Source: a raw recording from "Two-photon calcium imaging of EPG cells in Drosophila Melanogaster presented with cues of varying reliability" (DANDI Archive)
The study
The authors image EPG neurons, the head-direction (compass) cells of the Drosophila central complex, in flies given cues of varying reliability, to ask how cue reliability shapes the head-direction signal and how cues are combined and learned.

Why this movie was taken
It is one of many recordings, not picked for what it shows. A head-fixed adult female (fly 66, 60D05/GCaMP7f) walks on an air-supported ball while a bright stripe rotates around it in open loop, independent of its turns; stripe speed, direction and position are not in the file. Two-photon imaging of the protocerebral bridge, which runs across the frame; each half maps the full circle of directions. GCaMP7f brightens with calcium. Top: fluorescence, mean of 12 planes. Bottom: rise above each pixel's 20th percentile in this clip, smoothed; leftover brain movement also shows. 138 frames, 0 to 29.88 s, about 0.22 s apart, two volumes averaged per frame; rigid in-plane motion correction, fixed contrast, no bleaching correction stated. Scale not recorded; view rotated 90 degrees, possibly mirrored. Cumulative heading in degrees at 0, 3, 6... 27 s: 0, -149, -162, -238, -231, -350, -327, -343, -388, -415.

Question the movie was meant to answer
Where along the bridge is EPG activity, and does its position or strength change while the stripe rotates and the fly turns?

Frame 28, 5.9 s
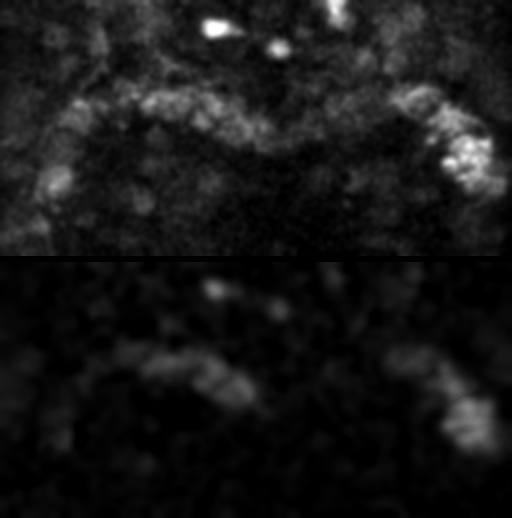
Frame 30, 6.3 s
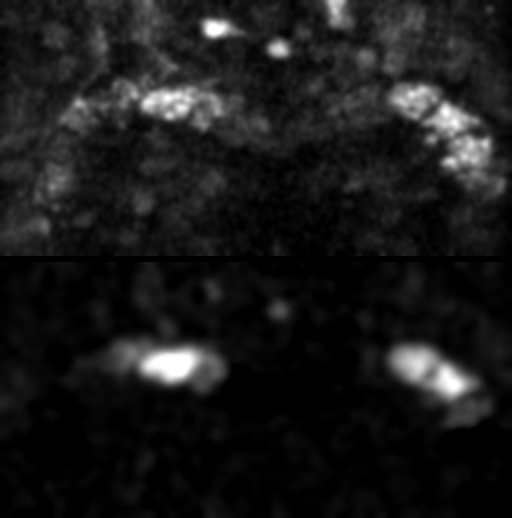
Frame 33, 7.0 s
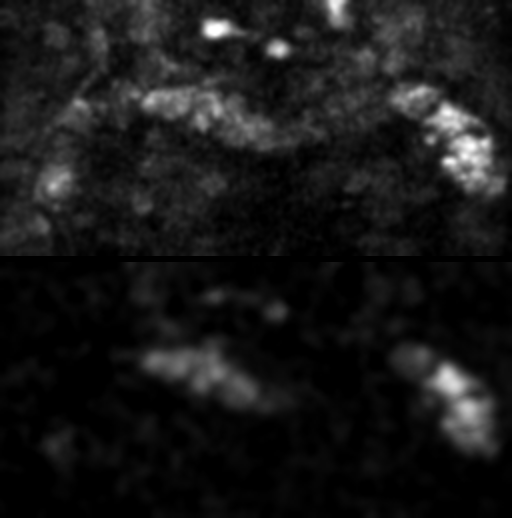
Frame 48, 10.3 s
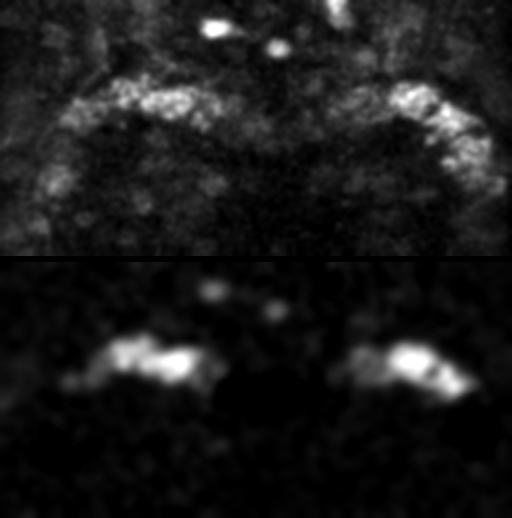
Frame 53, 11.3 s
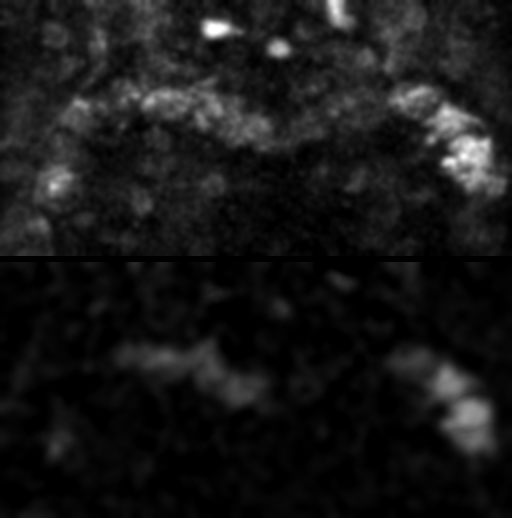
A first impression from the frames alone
Sawtooth cycle: slow, fading drift toward the wrap, then a rapid snap back to a strong heading. Seen: after the strong states near 4.6, 6.5, 10.3 and 16.1 s, both copies slide toward the wrap over roughly 1 to 1.5 s while dimming. Strong activity then reappears at nearly the same mid-bridge glomeruli within about 0.2 to 0.4 s (6.1-6.3, 8.3-8.5, 10.0-10.3, 15.7-15.9, 17.7-17.9 s). Established: a ring attractor following a steadily rotating landmark should advance around the ring. Inference: the bump may track the stripe over only part of each lap, lose drive, and be re-captured when the stripe reaches an effective position (for example after a display gap, a blind region or weakly learned ring-neuron weights). The fast return could complete the lap or be a reset. This asymmetry would explain the rocking and the dimming together, which a symmetric tug between two cues would not.

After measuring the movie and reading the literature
Fly compass flickers once per probable stripe lap
In one fly watching a rotating stripe, compass activity rocked between a bright site and a dimmer one about every two seconds, probably once per lap of the stripe, instead of steadily circling with it.

The specific claim, a slow drift followed by a fast snap, is not established. Mean outward and return speeds are equal in frames 22-83 (150 and 155 deg/s), the refutation the reader named, though at 0.22 s rather than full volume rate. Lap-averaged, the outward leg takes about two thirds to three quarters of the cycle, but resampled laps include symmetry. Brightness looks more asymmetric: about 0.4 s up, 1.1 s down.

What is there is a rhythm. Activity in both halves flares at one mid-bridge site, dims, and usually sits near the wrap before flaring again. On a clock fitted afterwards, 11 of 11 beats in the first 20 s have a flare, 0 of 4 beats at 22-28 s do, and two flares are off beat. The spectral peak is 1.94-1.96 s.

The stripe's lap is the likeliest clock. All 5 open-loop movies, from three flies, have a peak near 1.95 s (2) or 3.9 s (3); the one closed-loop movie has none. The paper lists 180 and 90 deg/s, laps of 2.0 and 4.0 s. In fly 64 the bump makes 5.8 net laps in about 7.7 periods, but it is the only movie of five with steady lapping, and the measured period misses the nominal one by 2-3%.

Two readings of the cycle remain. A brief pulse at one site, decaying through a slow calcium indicator over a weak state elsewhere, would pull the decoded angle outward with nothing moving. One fixed pattern changing in strength reproduces the folded angle in 2 of 2 movies at 1.95 s and does worse in 3 of 3 at 3.9 s; assumed deconvolution removes, indeed reverses, the asymmetry. Alternatively the bump really slides, as some cycles suggest. I lean slightly to the first. Averaging two volumes, folding laps with jitter, and averaging 12 planes could each turn a fast travelling bump into an apparent crossfade, and I ran no synthetic control. Baseline subtraction did not create the flares: I used the fluorescence panel with its own dF/F. Movement was not measured against lap phase.

So the reader's idea that the stripe is effective over only part of its lap is plausible and its recapture account is not excluded. A blind sector is less likely on a 360-degree panorama, though one upper panel was missing. Why that sector is favoured, and the role of the fly's turning (right sign, too coarsely sampled), are untested.

The nearest paper is the source itself. Extended Data Fig. 7 (bottom) probably shows these trials, and I could not see it. Landmark capture and resetting are known; what is left is a description of rocking in two movies. The decisive test is single-volume activity aligned to logged stripe position at all speeds.

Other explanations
1. True sawtooth (partial tracking, loss, recapture): some single cycles slide outward; against, equal mean step speeds, bootstraps including symmetry, asymmetry not surviving assumed deconvolution. Not excluded. About 0.35. Its 'effective stripe position once per lap' idea is shared with the preferred account.
2. Return completes the lap: harmonic latencies order as one lap in the minus direction (0.7, 1.2, 1.65 s), but the low-phase amplitude is small (0.03-0.08) and folded winding is 0. Locking is about equal for the two directions (0.31 and 0.24). About 0.1.
3. Self-motion against the stripe: the fly turns -415 deg; bump moves opposite to heading in the closed-loop movie, and r=-0.41 here, though one of 26 circular shifts gives larger |r| (0.45). One-second heading cannot resolve a 1.95 s rhythm, so turns locked to the stripe are untested. Contributor about 0.4; sole cause about 0.05.
4. Display gap: panorama covers 360 deg, one upper panel removed on the fly's right. About 0.1 as a contributor.
5. Brain movement, focus or bleaching: opposite changes at two bridge sites, alike in both halves, argue against. I did not measure displacement or z-motion against the lap clock; residual movement is visible. About 0.05.

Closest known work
PMC12321575 (opened, passages): nearest. Same dataset and stimulus; Extended Data Fig. 7 unseen; no per-lap rocking in the text read.
PMC5440168 (opened, matched passage): self-motion moves the bump; cites others that cue jumps can reset it. Mostly darkness.
PMC11365315 (opened, matched passages): ring attractor model with travelling cue, self-motion and winner-take-all at large conflict; no recordings of rocking.
PMC10354184 (opened, matched passages): monarch central complex tuning directedness depends on the angular velocity of a rotating sun (20-80 deg/s); single units, slower.
PMC4704792, PMC8115876, PMC7753972, PMC6320684: tried, not in the open collection, so not compared. Searches: checks.
Left as new: only the description of once-per-period rocking between two sites, in 2 movies.

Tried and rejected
Step-speed asymmetry: none. Lap bootstrap of timing: includes symmetry. Standing index: fly 64, which travels, scores 0.87 against main 0.92, so not a discriminator. NMF rank: not discriminating. Stripe direction from locking sign: unresolved. Flare clock plus heading: R 0.94 against 0.90 without, each with refitted period, 11 selected events; undecided. Heading rhythm: 1 s sampling too coarse.
NOT RUN: synthetic sawtooth control for crossfade and deconvolution; movement against lap phase; significance of periods in the other movies. Cannot run from these files: full volume rate, stripe-aligned averages.

